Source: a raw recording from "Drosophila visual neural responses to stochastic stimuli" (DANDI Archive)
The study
The authors alter single cell types in the fly motion-detection circuit, mainly through ion channel expression, and ask how input timing sets speed tuning. Direction-selective T4 (light edges) and T5 (dark edges) neurons are imaged by two-photon microscopy (930 nm) in the optic lobe of living flies viewing visual stimuli. T4 is excited by Mi1 and Tm3 and inhibited by Mi4 and CT1.

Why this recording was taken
It is one of many, across manipulations and controls, and was not chosen for what it shows; it may be uneventful. This female has Mi4 synapses blocked by tetanus toxin (T4T5_GC6f_Mi4_TNT). T4/T5 express GCaMP6f, brighter when calcium rises. Left: fluorescence, fixed contrast. Right: dF/F against each pixel's 25th percentile, black -35.6% to white +643.3%, dim pixels damped. The clip is raw frames 1-780 of 12762, 4 averaged per frame (195 frames, about 0.31 s apart, 0-59.69 s, assuming 13 Hz; the series header says 3 Hz). Smoothed 1 px, enlarged 2x; scale and stimulus times not stored. Frames appear already motion-corrected, so black margins or jumps can occur; bleaching is uncorrected. Stripes or uniform flicker are probably stray stimulus light. No structures are labelled.
Question for the movie: does T4/T5 calcium fluorescence change during this minute, and if so where, when and how strongly?

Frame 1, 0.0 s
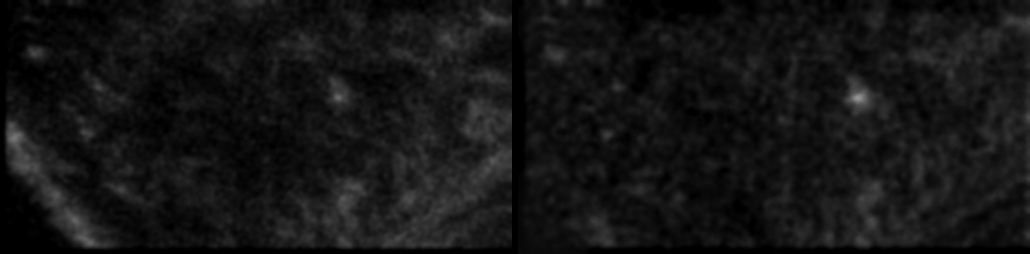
T4 and T5 neurons are the first direction-selective cells in the fly's motion pathway, T4 signalling moving light edges and T5 dark ones. Each column holds several subtypes tuned to different directions, and in other work their axons sort by preferred direction into the four layers of the lobula plate. A T4 dendrite in the medulla compares inputs arriving from neighbouring points with different timing: Mi1 and Tm3 excite it, while Mi4 and CT1 inhibit it. Tetanus toxin cleaves synaptobrevin, so Mi4 here should release little transmitter, and T4 should lose one of its inhibitory inputs. T5 receives different inputs and should be affected less directly. GCaMP6f reports the resulting calcium, but with no control or stimulus times, this clip alone cannot show what losing Mi4 does.

At the start, most T4/T5 processes are near their resting calcium: the tissue is dim and grainy, and dF/F is low almost everywhere. One small spot within the tissue is clearly raised, with a weaker patch below it, so a few processes, perhaps axon terminals, may already be active. The bright band along one edge shows little matching dF/F, so it is probably high baseline fluorescence rather than activity.

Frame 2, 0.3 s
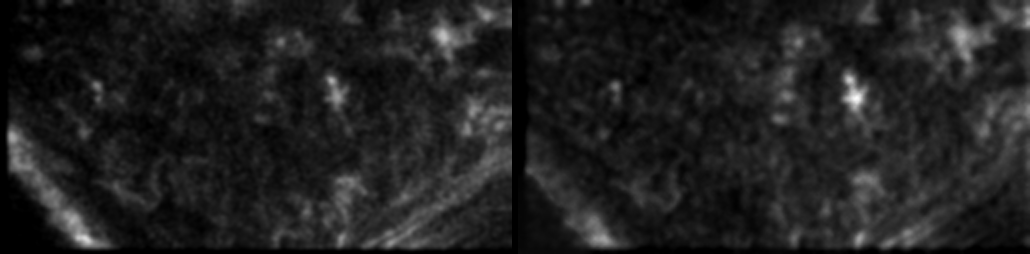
Several separate groups of T4/T5 processes raise their calcium together within about a third of a second. The spot that was already active brightens and lengthens into a short branched shape. A row of small puncta appears beside it, and larger patches light up toward the far side of the tissue, where there was almost no signal before. Much of the tissue between them stays dark, so stray light brightening everything evenly is unlikely.

GCaMP6f is fast enough to report such a rise. Near-simultaneous onset in scattered processes suggests a shared input, probably visual motion or a contrast change exciting many columns at once, though stimulus times are unknown. The patchiness could reflect which subtypes or columns were driven.

The bright edge band and a bundle of parallel, fibre-like processes also gain dF/F, so the band is not simply static baseline as I suggested. Because those fibres also look sharper, a slight tissue movement could contribute there.

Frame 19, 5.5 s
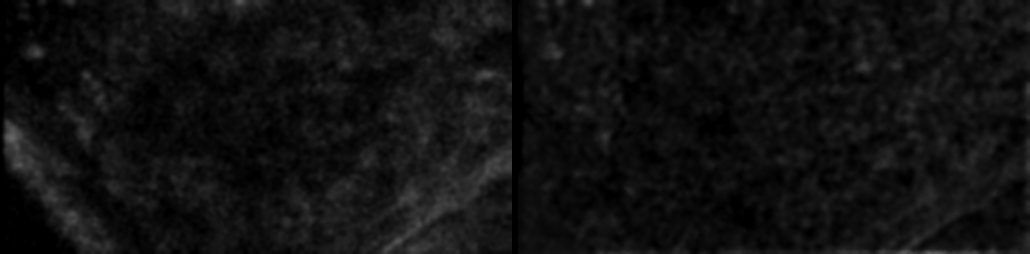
The T4/T5 calcium signal peaks at about 0.6 s, collapses to near baseline within about three seconds, and nothing comparable follows up to 5.5 s. Before it fades, the branched spot hands over to a patch on its edge-band side, which is brightest at 0.6-0.9 s, while the far patch also peaks at 0.6 s. The branched spot is essentially gone by 1.2 s, and the far patch fades by about 2-3 s. As calcium is pumped out and buffered, GCaMP6f loses its brightness over a few hundred milliseconds, so a brief response could end this fast.

The fibre bundle behaves differently: several parallel fibres and a fine mesh give way to one sharp line, clear from about 1.5 s and faint by 3.7 s. Calcium decay should dim the same fibres rather than replace them, so the brain may have shifted slightly in depth there. Movement alone is a poor explanation for the whole burst, because recordings of five other flies, including an unmanipulated control, also rise within the first second. That favours a shared visual drive. The later quiet suggests low T4/T5 activity in this plane.

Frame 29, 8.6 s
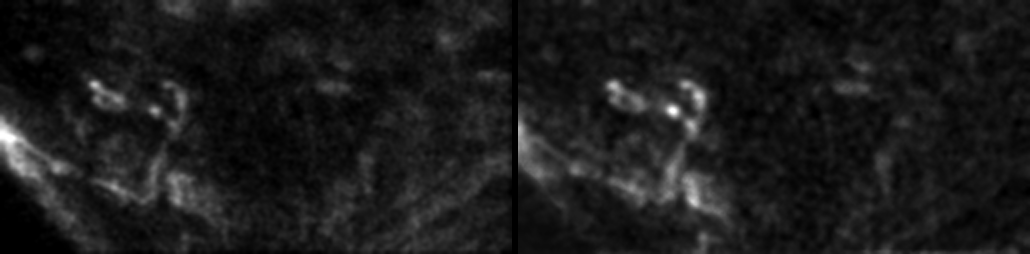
After about two quiet seconds, a small group of T4/T5 processes raises its calcium strongly, while most of the tissue stays near baseline. Only a faint patch near the far side interrupts the quiet, at 6.2 s, and it is gone by 7.1 s. A small looped process, dimly visible beforehand, brightens at 8.0 s. By 8.6 s a neighbouring hooked process, a compact punctum and a stalk leading to a broader patch and fibre have joined it. The punctum nears the top of the dF/F scale, a several-fold rise.

The beaded loop and hook could be axon terminals, with the stalk as a connecting neurite, but one cell or several cannot be told apart. The staggered onset would suit a moving edge crossing neighbouring columns, or calcium spreading along connected processes.

The loop brightens in place, which favours a real calcium rise. The edge band joins in from one end only: by 8.6 s its part beside these processes has gained about 150%, while its far end is still near baseline. A depth shift should affect the whole band, so this is probably calcium in T4/T5 neurites there.

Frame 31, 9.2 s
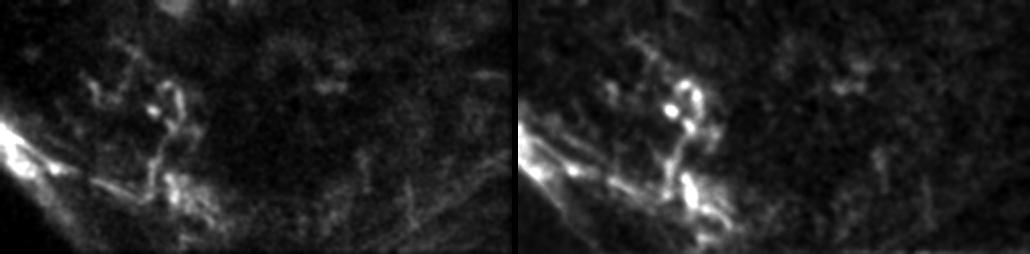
The same small group of T4/T5 processes keeps gaining calcium, but which parts are bright is changing. The hook and its punctum strengthen, and the short thick process at the foot of the stalk climbs fastest. Both punctum and foot reach the top of the dF/F scale by 9.2 s, a gain of at least 640% over baseline. The loop that led this event is already fading, while a thin branch beyond the hook emerges. That sequence would suit excitation passing between neighbouring columns, with each process responding in turn.

The stalk blurs at 8.9 s and then sharpens, and the loop opens into a different outline, so focus probably shifts a little between moments and changes how sharp each process looks. It does not account for the rise: averaged over an area wide enough to include the blur, the foot climbs steadily from 8.3 to 9.2 s. The edge band keeps gaining at its near end, now about 300%, while its far end stays near baseline, which again suits calcium rather than movement. The stalk now appears to continue into the fibre toward the edge band, perhaps a neurite serving this arbor.

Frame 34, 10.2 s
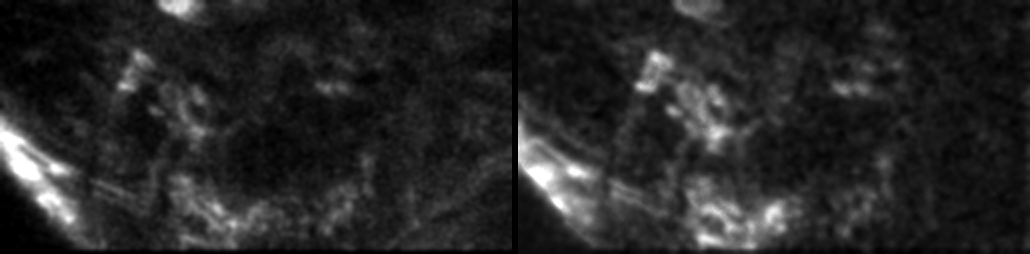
The T4/T5 processes that were brightest are losing signal while neighbouring ones gain it, so the event spreads rather than simply ending. The thick process falls steadily to about half its peak by 10.2 s, when the stalk is also faint; the punctum stays bright until 9.8 s before dimming. Meanwhile the patch beside the hook strengthens, a separate two-rung process on its edge-band side jumps to several hundred percent, and the lower patch extends away from the edge band into a new bright spot.

Calcium clearance could explain the fading, and staggered input to adjacent columns the recruitment. However, the new signals appear on opposite sides of the original group, which fits poorly with a single edge sweeping one way. Outlines sharpen and blur between moments, but the thick process declines smoothly through them, as clearing calcium should. It lies beside the stalk, across a dark gap, so it may belong to another cell. Along the edge band the brightest part is also moving, from the end nearest these processes toward the other end, so the spread probably involves neurites there too.

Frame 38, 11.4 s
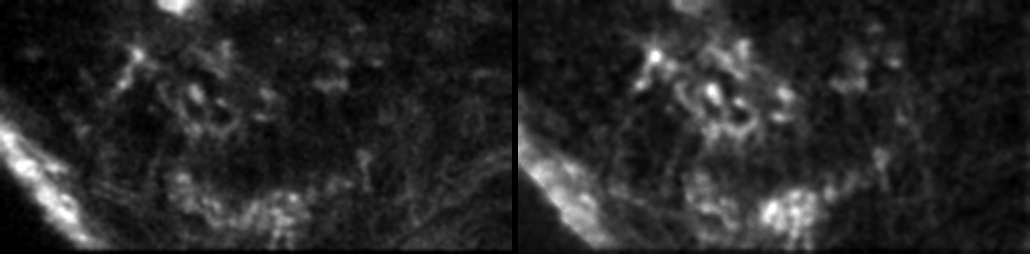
T4/T5 activity continues to move through the tissue, with neighbouring processes recruited as others fade. In the lower band, the part nearest the edge band weakens by 11.4 s, while signal ahead of it spreads into a cluster of puncta, perhaps axon terminals, that climbs from about 120% at 10.2 s to 370% at 11.4 s. In the upper group, the two-rung process, now seen as a hook, peaks around 10.8 s. Beside it the original arbor, now a ladder-like group, gains strong puncta, and more appear beyond it by 11.4 s.

Apart from that hooked process, both groups extend in the same direction, away from the edge band. I earlier called the new signals a poor fit to one sweeping edge, but two bands advancing in parallel would suit it, if they are separate layers or neuropils mapping the same columns. That remains a guess. The edge band shows its own orderly advance: its peak passes from one end at about 9.5 s to the other at about 11.7 s. A travelling calcium response explains that better than a depth shift.

A forked branch, faint at 10.2 s, becomes clear at 10.8 s. Sharpness alternates between moments, so focus probably shapes its outline, but the lower cluster gains throughout.

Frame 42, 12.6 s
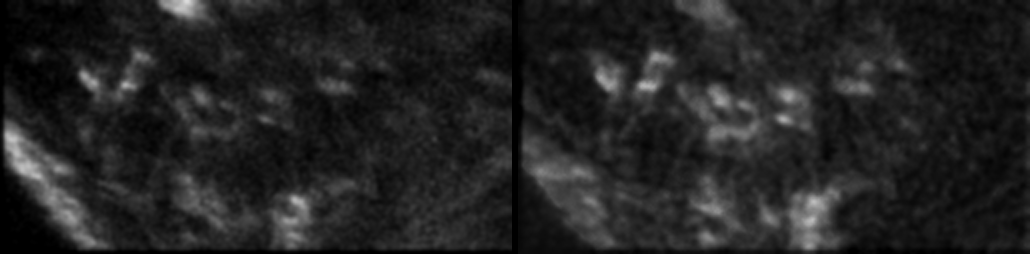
A further small group of T4/T5 processes raises its calcium abruptly while the earlier ones begin to subside. On the edge-band side of the two-beaded hook, a few puncta appear at 11.7 s. At 12.0 s a compact process above them jumps within one interval from near baseline to about 300%. It then declines smoothly, to about 210% at 12.6 s, when the puncta are almost gone. A faint link joins them at 12.3 s, so they may be one neurite and its swellings, active together. A rise this fast with a slower decay is the shape expected of a calcium transient.

This recruitment lies toward the edge band, which weakens my idea of two bands advancing away from it. The lower cluster loses its nearer part but keeps its far part, while the ladder-like group dims gradually, as expected if calcium is being cleared. The edge band also declines gradually along its whole length after its wave has passed, which fits clearance too.

A fine fibre comes and goes and the compact process looks blurred at 12.6 s, so focus still alternates. The hooked process beside it stays raised as the compact one rises and falls, so the transient is local.

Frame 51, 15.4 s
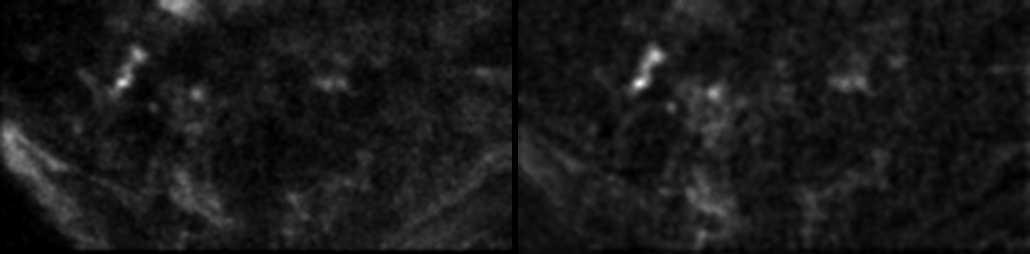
Most of the T4/T5 processes active since 8 s now return toward baseline, but one stays active. The lower cluster, still strong at 12.9 s, falls by half by 13.5 s and is faint by 15.4 s. The ladder-like group looks suddenly dimmer at 13.5 s mainly because it blurs; its overall signal falls slowly and is still about 135% above baseline, though diffuse, at 15.4 s. Focus alternates: at 12.9 s everything sharpens and fine branches appear. However, the cluster weakens steadily across the sharper moments (12.9, 14.5 and 15.4 s), so real calcium decline is likely. This slow tail outlasts GCaMP6f's own decay, suggesting that input waned rather than stopped at once.

The two-beaded process in the upper group remains bright while its neighbour toward the edge band fades. It blurs around 14.2 s but recovers in place, suggesting sustained or repeated calcium entry. Lost Mi4 inhibition could prolong a T4 response, but lasting stimulation could too, and this could be T5.

The far fibres reappear with almost no dF/F gain, so they probably show resting fluorescence rather than activity.

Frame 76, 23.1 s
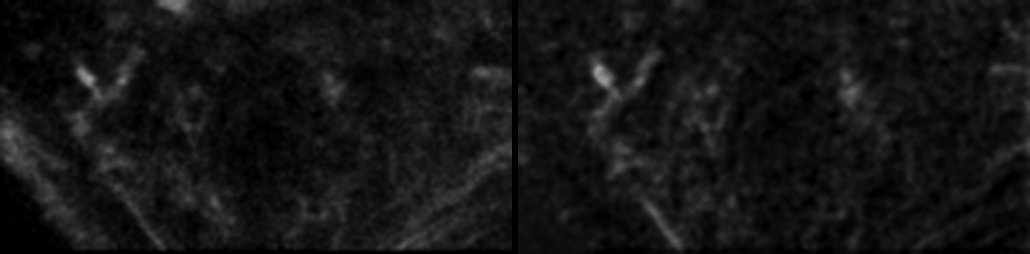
A single T4/T5 process stays active for several more seconds while most of the others remain near rest. The two-beaded process sags until about 16.3 s, then nearly doubles by 17 s, and its lower bead nears the top of the dF/F scale at 17.8 s; it is still clearly raised at 21.8 s. GCaMP6f alone would decay far sooner, so calcium entry is probably sustained and renewed. Its outline alternates between a straight bar and a hook or loop, as focus shifts, but the rebound holds when the whole area is averaged.

Nearer the edge band, a patch of processes flares at 18.8 s and again more strongly at 20.3 s, and is gone by 21.8 s. As the beaded process finally fades from 21.8 s, the compact process beside it, last active at 12 s, rises abruptly, peaks at 22.2-22.8 s and is already fading by 23.1 s. The two then meet at a fork with a shared stem. They may be branches of one neuron, though overlap is possible; if so, they can be active at different times. A straight fibre sharpens over the same second, but the compact process's rise spans several moments, so it is probably a real transient.

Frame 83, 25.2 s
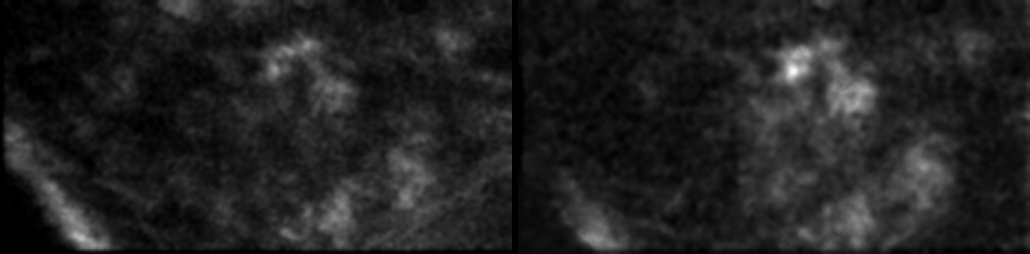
A new group of T4/T5 processes, farther from the edge band than the fork, raises its calcium strongly while the fork fades. It is the same spot that was active when the clip began. Faint at 23.1 s, it brightens in place through 23.4 and 23.7 s, and by 24.0 s its puncta reach the top of the dF/F scale. A strand in the lower band, opposite this cluster, rises over the same second. Such paired activity would suit matching columns in two layers or neuropils driven together.

Activity then spreads: by 24.6 s an arched process is bright on the cluster's edge-band side, and by 25.2 s it outshines the fading cluster. The opening burst made the same handover, from this spot to this side, so the tissue is repeating a sequence about 24 s later. Meanwhile the lower band gains a patch on its far side. These opposite directions further weaken my idea of two bands advancing in parallel.

From 24.6 s one end of the edge band gains nearly 190% while the other stays near baseline, so this is probably local calcium rather than tissue movement. The straight-sided haze may include stray stimulus light.

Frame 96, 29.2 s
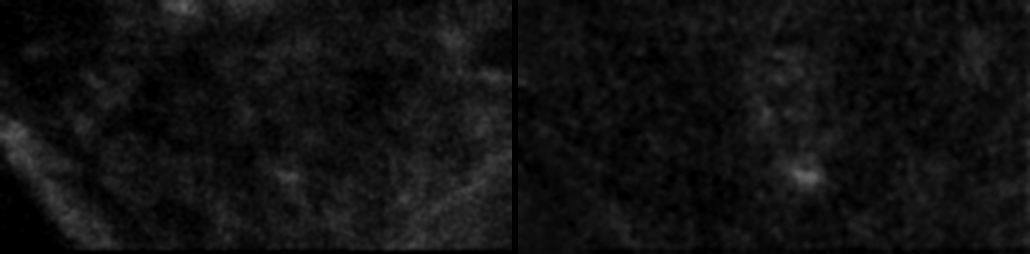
The T4/T5 group that dominated at 25 s returns toward rest, while one small process in the lower band takes over and outlasts it. The cluster beyond the arched process collapses by 25.8 s. The arch holds its bright puncta until then, then fades by 27.1 s. The new process, directly across the tissue from the arch, is already near its maximum at 25.5 s, holds there until about 27 s and is still about 100% above baseline at 29.2 s. It stays in place through alternating sharp and blurred moments, so its calcium rise is probably real, and several seconds suggests continuing input.

The lower band's activity thus shifted toward the edge band, just as the upper group's had. This revises my emphasis on opposite directions and favours matching columns in two layers. It is not the whole story: a patch on the far side of the lower band also stays raised until about 28 s, and a separate process at the far corner brightens again at 27.7 s, so several regions are driven for differing times.

The edge band's dF/F falls back smoothly with the rest, as clearing calcium would. By 29.2 s most processes in this plane are near baseline.

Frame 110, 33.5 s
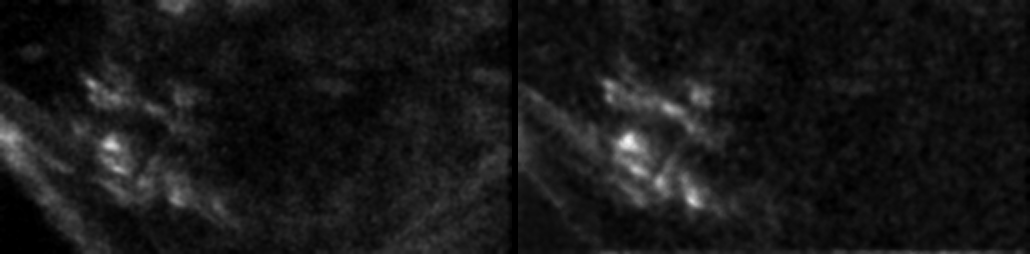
After a near-silent moment, two groups of T4/T5 processes close to the edge band raise their calcium together, the broadest response since 25 s. The lingering lower-band process first fades to a faint branched outline, reappears briefly at 31.4 s and is gone by 32.0 s, when almost the whole plane is at baseline. By 32.9 s puncta have appeared in both bands, and by 33.5 s each band has brightened and lengthened away from the edge band, with lower puncta nearing the top of the dF/F scale. The rest of the tissue stays dark, so uniform stray light cannot explain this.

The joint onset on both sides of a dark gap supports matching columns in two layers receiving the same visual drive, and their parallel extension revives my idea of an edge crossing neighbouring columns. The edge band follows rather than leads: it is at baseline at 32.9-33.2 s and gains only about 50%, at its near end, by 33.5 s. The puncta therefore rise first, without any sign of the tissue shifting, which is strong evidence for calcium entry. The response comes about 25 s after the one that began at 8 s in the same region, and recordings of other flies also rise at about this time.

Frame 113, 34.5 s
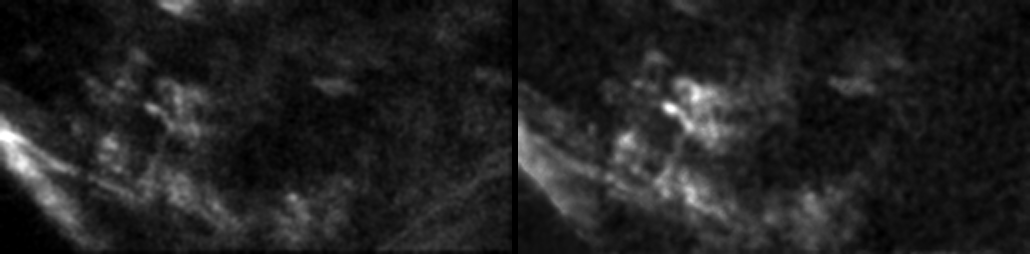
T4/T5 activity shifts away from the edge band in both bands at once, as neighbouring processes are recruited and the first ones weaken. Puncta in both bands reach the top of the dF/F scale at 33.8 s. By 34.5 s those nearest the edge band have dimmed, the upper group has widened into a dense patch on its far side, and a separate lower cluster, faint at 34.2 s, has become clear. This parallel advance within about a second suits an edge crossing neighbouring columns.

A thin neurite crosses the dark gap, clear from 33.8 s, running from a fork in the upper group to a punctum in the lower band. Its punctum, fork and stalk match those active at 8.6-9.2 s, so the same arbor has been driven again. The bands may therefore hold parts of the same neurons, and their joint activity need not mean two layers driven separately, as I proposed.

Sharpening at 33.8 s exaggerates the puncta, but the edge band now gains several hundred percent at its near end and only about 50% at its far end, so it too is probably responding, not drifting through focus. One upper punctum stays bright in place throughout, favouring real calcium elevation there.

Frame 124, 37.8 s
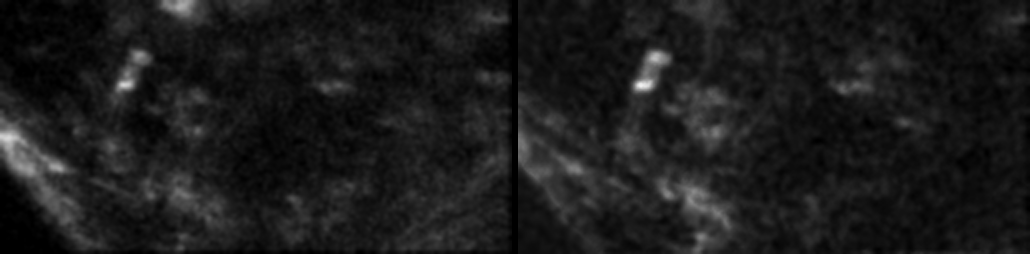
The forked T4/T5 arbor stays active for about another second and then falls toward rest, while the beaded process beside it takes over. This is the same two-beaded process that outlasted its neighbours from 10 to 22 s, rising again about three seconds after the region's first response. At 35.7 s the thin neurite crossing the dark gap joins a fork bearing a punctum and several beaded branches, like a connecting neurite feeding an axon terminal. At its other end it seems to meet a fine fibre from the edge band, which supports one arbor spanning both bands, though overlap is possible.

Between the sharp moments at 35.7 and 36.6 s, the arbor dims while the beaded process brightens. By 37.8 s that process is the strongest signal and the arbor is faint, so this exchange is more than focus. In the lower band, the far cluster fades first and a nearer strand lingers.

The beaded process lies on the arbor's edge-band side, which fits poorly with one edge sweeping steadily away; it may be a differently tuned subtype or receive a later drive. The edge band peaks at about 35.4 s and decays smoothly over the next seconds, as the arbor does, so both probably reflect calcium being cleared.

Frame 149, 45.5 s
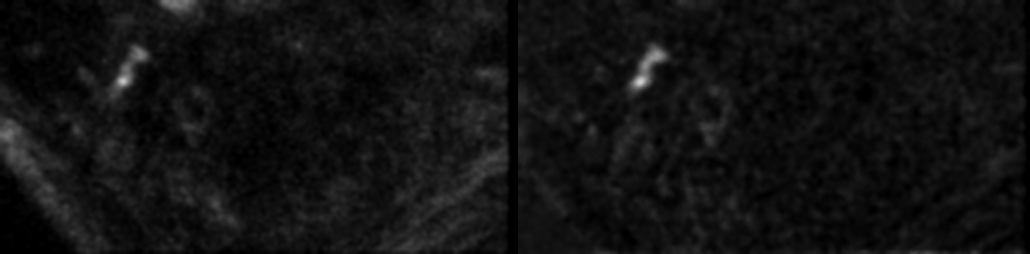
Nearly all the T4/T5 processes settle back to rest, while the beaded process stays raised for almost eight seconds. The lower band fades gradually and is only a faint haze by about 41.8 s; a compact far-side process follows a similar course, and so does the edge band. Because these declines outlast GCaMP6f's own decay, input or residual calcium probably waned gradually.

The beaded process weakens from about 210% to 145% by 40.9 s, recovers partly by 42.2 s, when it is sharp and bright again, and stays near 170% at 45.5 s. Its outline changes from two beads to a small ladder and back as focus alternates, but the averaged signal never approaches rest. Continued calcium entry is likely; the same process was at baseline before 33 s, so constant high resting fluorescence is a poor explanation. Losing Mi4 inhibition might prolong a T4 response, though this could be T5.

Nearer the edge band, the patch that flared at 19-20 s rises again to about 170% at 43.7 s and fades by 45.5 s. The former arbor leaves only a faint ring-like outline, and two far puncta seen at 44.3 s are gone by 45.5 s. Far-side fibres reappear with little dF/F gain, again suggesting resting fluorescence.

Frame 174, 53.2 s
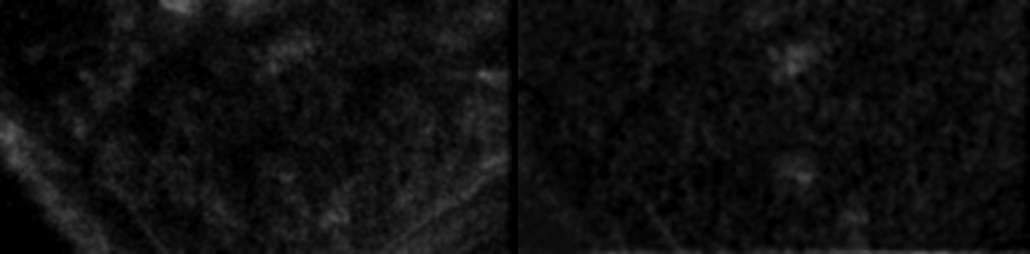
The T4/T5 population gives one more broad response, after which most of its processes, including the long-active beaded one, return to rest. It begins far from the edge band: the spot that led the responses at 0.3 and 23-24 s rises at 47.1 s and reaches nearly 280% at 47.4 s. By 48.0 s patches in both bands have joined, while much of the tissue between stays darker. The arched process on the spot's edge-band side then takes over, peaking near 49.8 s, the same order as in those two episodes. Scattered but ordered recruitment suits shared visual drive better than even stray light.

On the beaded process's edge-band side, the compact process active at 12 and 22 s climbs from 48.3 s to the top of the dF/F scale at 49.2 s and decays over about a second and a half. Fine branches also sharpen at the peak, but the smooth rise and fall point to a calcium transient. Its tail narrows toward the beaded process's foot, so they may share a neurite.

The compact process is gone by 50.8 s and the beaded one nearly so. Farther from the edge band, the branched patch and a spot across the tissue fade together in place until 53.2 s, again suiting matching columns, or one arbor spanning both bands.

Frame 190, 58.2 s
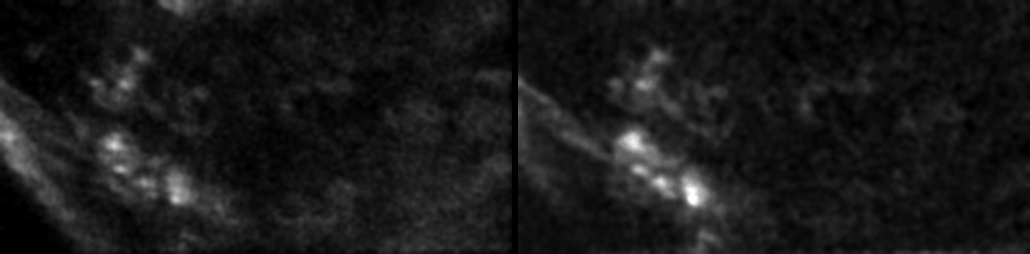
After a near-silent moment, T4/T5 processes close to the edge band raise their calcium in both bands. The earlier branched patch and the spot across from it fall fully to baseline by 55.4 s and return weakly together at 56.6 s, again suiting matching columns or one arbor responding once more.

By 57.2 s puncta are bright in both bands. By 58.2 s the lower band has become a chain of puncta lengthening away from the edge band, its brightest reaching the top of the dF/F scale, while the upper group gains faint branches. The nearest patch strengthens roughly in place, and it passes 300% while the edge band is still near baseline; the band starts to gain only at 58.2 s. That order favours real calcium entry in the puncta over a shift of the tissue.

This resembles the event at 32.9-33.5 s, about 24 s earlier, itself about 25 s after the 8 s onset. Recordings of other flies, including an unmanipulated control, rise at nearly the same three times. A brain movement peculiar to this fly could not keep that shared schedule, so a repeating visual stimulus is the likely cause, even though its times are not stored.

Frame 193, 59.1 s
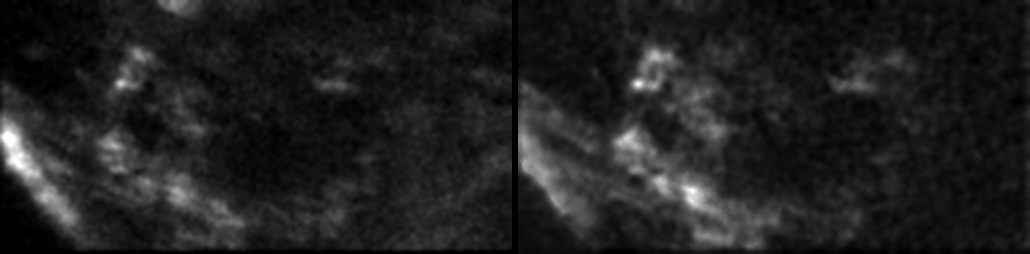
T4/T5 activity spreads away from the edge band in both bands, while the processes nearest that band begin to weaken. The lower patch closest to it peaks at 58.5-58.8 s and has lost about a fifth of its signal by 59.1 s, whereas the next puncta along the chain hold their level and fainter signal extends along its far end. Across the dark gap, a patch on the far side of the upper group strengthens steadily, and a compact process much farther away also rises.

This repeats the advance seen at 33.5-34.5 s, strengthening the case for a recurring stimulus crossing neighbouring columns. The edge band brightens again too, from its near end and later than the first puncta, as it did in both earlier episodes. It is therefore probably part of the response rather than a sign of movement, although a movement triggered by the stimulus cannot be excluded.

In the upper group, a process goes from loop to two beads and back within 0.6 s, too fast for remodelling and a focus change. It lies exactly where the earlier long-active beaded process did and climbs steadily through those changes, so that process has been recruited again.

